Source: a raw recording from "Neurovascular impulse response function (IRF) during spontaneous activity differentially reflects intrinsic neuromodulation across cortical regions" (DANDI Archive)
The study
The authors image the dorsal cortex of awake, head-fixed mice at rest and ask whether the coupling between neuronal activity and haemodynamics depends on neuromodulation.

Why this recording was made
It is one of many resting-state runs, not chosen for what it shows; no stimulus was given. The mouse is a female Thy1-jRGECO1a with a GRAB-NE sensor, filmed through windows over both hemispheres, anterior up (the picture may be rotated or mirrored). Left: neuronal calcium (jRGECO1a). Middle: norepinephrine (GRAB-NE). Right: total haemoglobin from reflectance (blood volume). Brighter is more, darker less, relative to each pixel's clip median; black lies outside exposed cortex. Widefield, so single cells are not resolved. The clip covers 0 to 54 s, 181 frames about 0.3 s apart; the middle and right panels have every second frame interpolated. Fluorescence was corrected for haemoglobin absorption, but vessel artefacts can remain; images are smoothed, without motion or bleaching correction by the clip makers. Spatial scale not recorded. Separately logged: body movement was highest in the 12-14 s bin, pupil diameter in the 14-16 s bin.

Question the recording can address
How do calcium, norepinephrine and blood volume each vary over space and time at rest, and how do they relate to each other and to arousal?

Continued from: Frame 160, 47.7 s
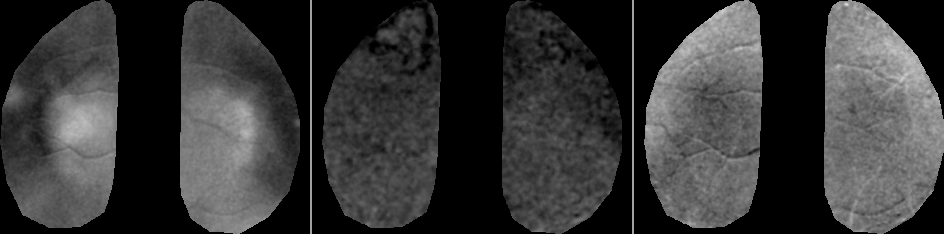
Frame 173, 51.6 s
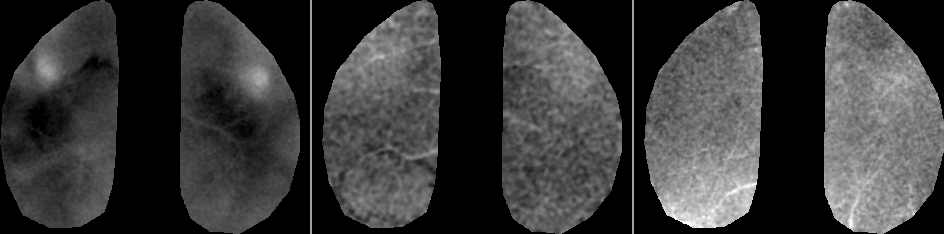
Blood again follows the neurons' territory, strengthening the case for neurovascular dilation. The medial-central surge lasts only about one frame; by 48.0 s both sides are largely quiet apart from small patches in one hemisphere. Neurons then fire across lateral and central cortex of both hemispheres at 49.2 s, posterolaterally at 49.5 s and posterior-medially at 49.8 s, as if the activity swept backward, and a posterior-medial focus persists in one hemisphere to 50.4 s. The blood-poor cores even out by about 49.2 s in one hemisphere and later in the other, and blood peaks cortex-wide at 50.4 s. Posterior cortex then stays full while the rest drains, holding over 1 µM more blood than other cortex in both hemispheres at 51.0 s, about a second after the activity there. A posterior-medial vessel, probably a dilating pial artery, stands out.

Neurons switch to two sharp anterolateral foci by 51.6 s, one of them active since about 50.7 s, as lateral-central cortex falls quiet. Norepinephrine rises anteriorly, only to about its median, while anterior blood drains, mainly in one hemisphere, so adrenergic constriction is plausible there. Vessel lines flipping from dark to bright again suggest haemoglobin error in that rise.

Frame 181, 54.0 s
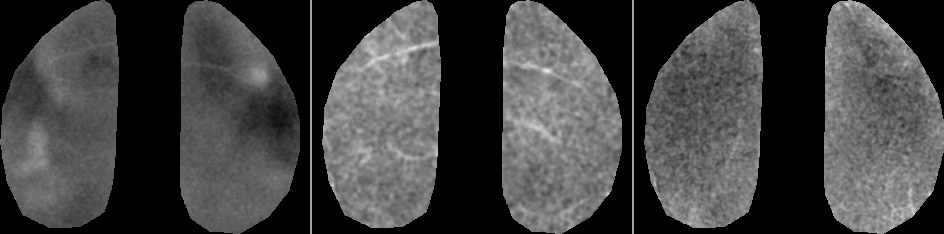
Neurons again drive a plausible local vascular response, which then gives way to a modest cortex-wide fall. The paired anterolateral foci fade unequally: one has largely gone by 51.9 s, while the other persists weakly to 52.8 s. Blood fills the anterolateral territory beside the longer-lasting focus most strongly, to 1.7 µM by 52.8 s, about a second after the sharp activity, and the other only slightly; this fits neurovascular dilation. Posterior cortex meanwhile loses most of its earlier filling, and a dark, probably constricting arterial branch appears in one hemisphere.

Norepinephrine falls to a low at 52.8 s, deepest anteriorly in the hemisphere that fills most. Low adrenergic tone could permit this filling, but a drop of about 1% between successive samples that matches local blood may be haemoglobin error. By 54.0 s norepinephrine is moderately above its median, most anteriorly and near its median posteriorly, and blood has fallen about 0.7 µM to just below its median, mainly in one hemisphere. One anterolateral focus has re-formed by 53.7 s, with lateral activity in the other hemisphere. Logged whisking rises in this last bin, so renewed arousal with adrenergic constriction is plausible, as is fading dilation; bright vessels in the norepinephrine map suggest its rise is exaggerated. The clip ends before any response to this last burst could appear.

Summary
Cortical neurons, locus coeruleus axons releasing norepinephrine and contractile arteries jointly shape blood volume: local activity can dilate arteries, while norepinephrine can constrict them. Neurons fired in brief, often mirrored patches as the cortex emptied and filled, with blood low near 3.6 and 8.4 s and high at 1.2, 6.0 and 12.0 s. Medial-central neurons surged from 10.8 to about 14.7 s, around the logged movement. Their blood followed within about a second and stayed high while the surround drained. Norepinephrine rose from about 12 s, peaked at 13.8 s and outlasted the neurons. Broad swings then recurred, with low blood near 19.2, 21.0, 25.8, 28.2 and 33.6 s, and shorter medial-central surges came at 31.2 and 32.4-33.0 s. From about 38 s norepinephrine stayed mostly below its median as the pupil shrank. Local filling after local activity continued: anterolaterally at 36.6 s, laterally at 43.8 and 46.2 s, posteriorly at 51.0 s and anterolaterally at 52.8 s. By 54.0 s norepinephrine was rising and blood had fallen slightly below its median.

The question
Partly. One cortex-wide signal carried about 85% of norepinephrine variance, 72% of blood and 57% of calcium. With that shared part removed, blood followed local calcium by about 1.2 s (r 0.53), no less before 36 s (0.52) than after (0.55). This clip therefore does not show that local coupling tightened when norepinephrine fell; even the 32.7 s surge left a small local excess. Across the cortex, norepinephrine and blood opposed each other weakly (r about -0.3), but both were high at 13.8 and 18.0 s and both low at 39.6 s. In another mouse with a norepinephrine-insensitive sensor, fast swings were almost as large and also opposed blood, so those here may be largely haemoglobin error. Slow swings were three times larger here, so the slow norepinephrine changes are more credible. In two-second bins norepinephrine tracked the pupil (r 0.76) more than movement (0.34); blood tracked movement (0.54), not the pupil. Residual haemoglobin signal, motion, interpolation and one main bout prevent firm claims about cause or norepinephrine-dependent coupling.

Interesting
1. Cortex-wide blood tended to rise about 0.9 s before cortex-wide calcium (r 0.56), although local blood followed local calcium. A systemic or arousal-linked drive may reach vessels first; in other work global haemodynamic changes follow the pupil with little delay (PMC4922613). The lead was weaker in a second recording of this mouse. Moderately sure of the pattern, unsure of its cause. Test: record heart rate, respiration and arterial pressure across many runs.

2. Medial-central cortex was almost synchronous between hemispheres (r 0.93), lateral cortex much less so (0.55). Medial-central surges often included the anterolateral foci (2.1, 11.7, 32.7 s) but occurred largely independently of lateral cortex. Whole-body movement may recruit the midline network, and separate whisker or face inputs each lateral area. Fairly sure of the pattern, unsure of its cause. Test: register to an atlas and relate each region to whisker and limb video.

3. In one posterior territory, bounded by a vessel, the fast norepinephrine signal rose and fell with blood, whereas in anterior cortex it moved opposite to blood. It was therefore less low at 0.0 s and barely raised at 33.6 s. Uneven correction for haemoglobin is the likeliest reason; sensor expression or innervation could add. Fairly sure of the pattern, not of any difference in release. Test: image the insensitive sensor with the same correction, then compare sensor and axon density by histology.

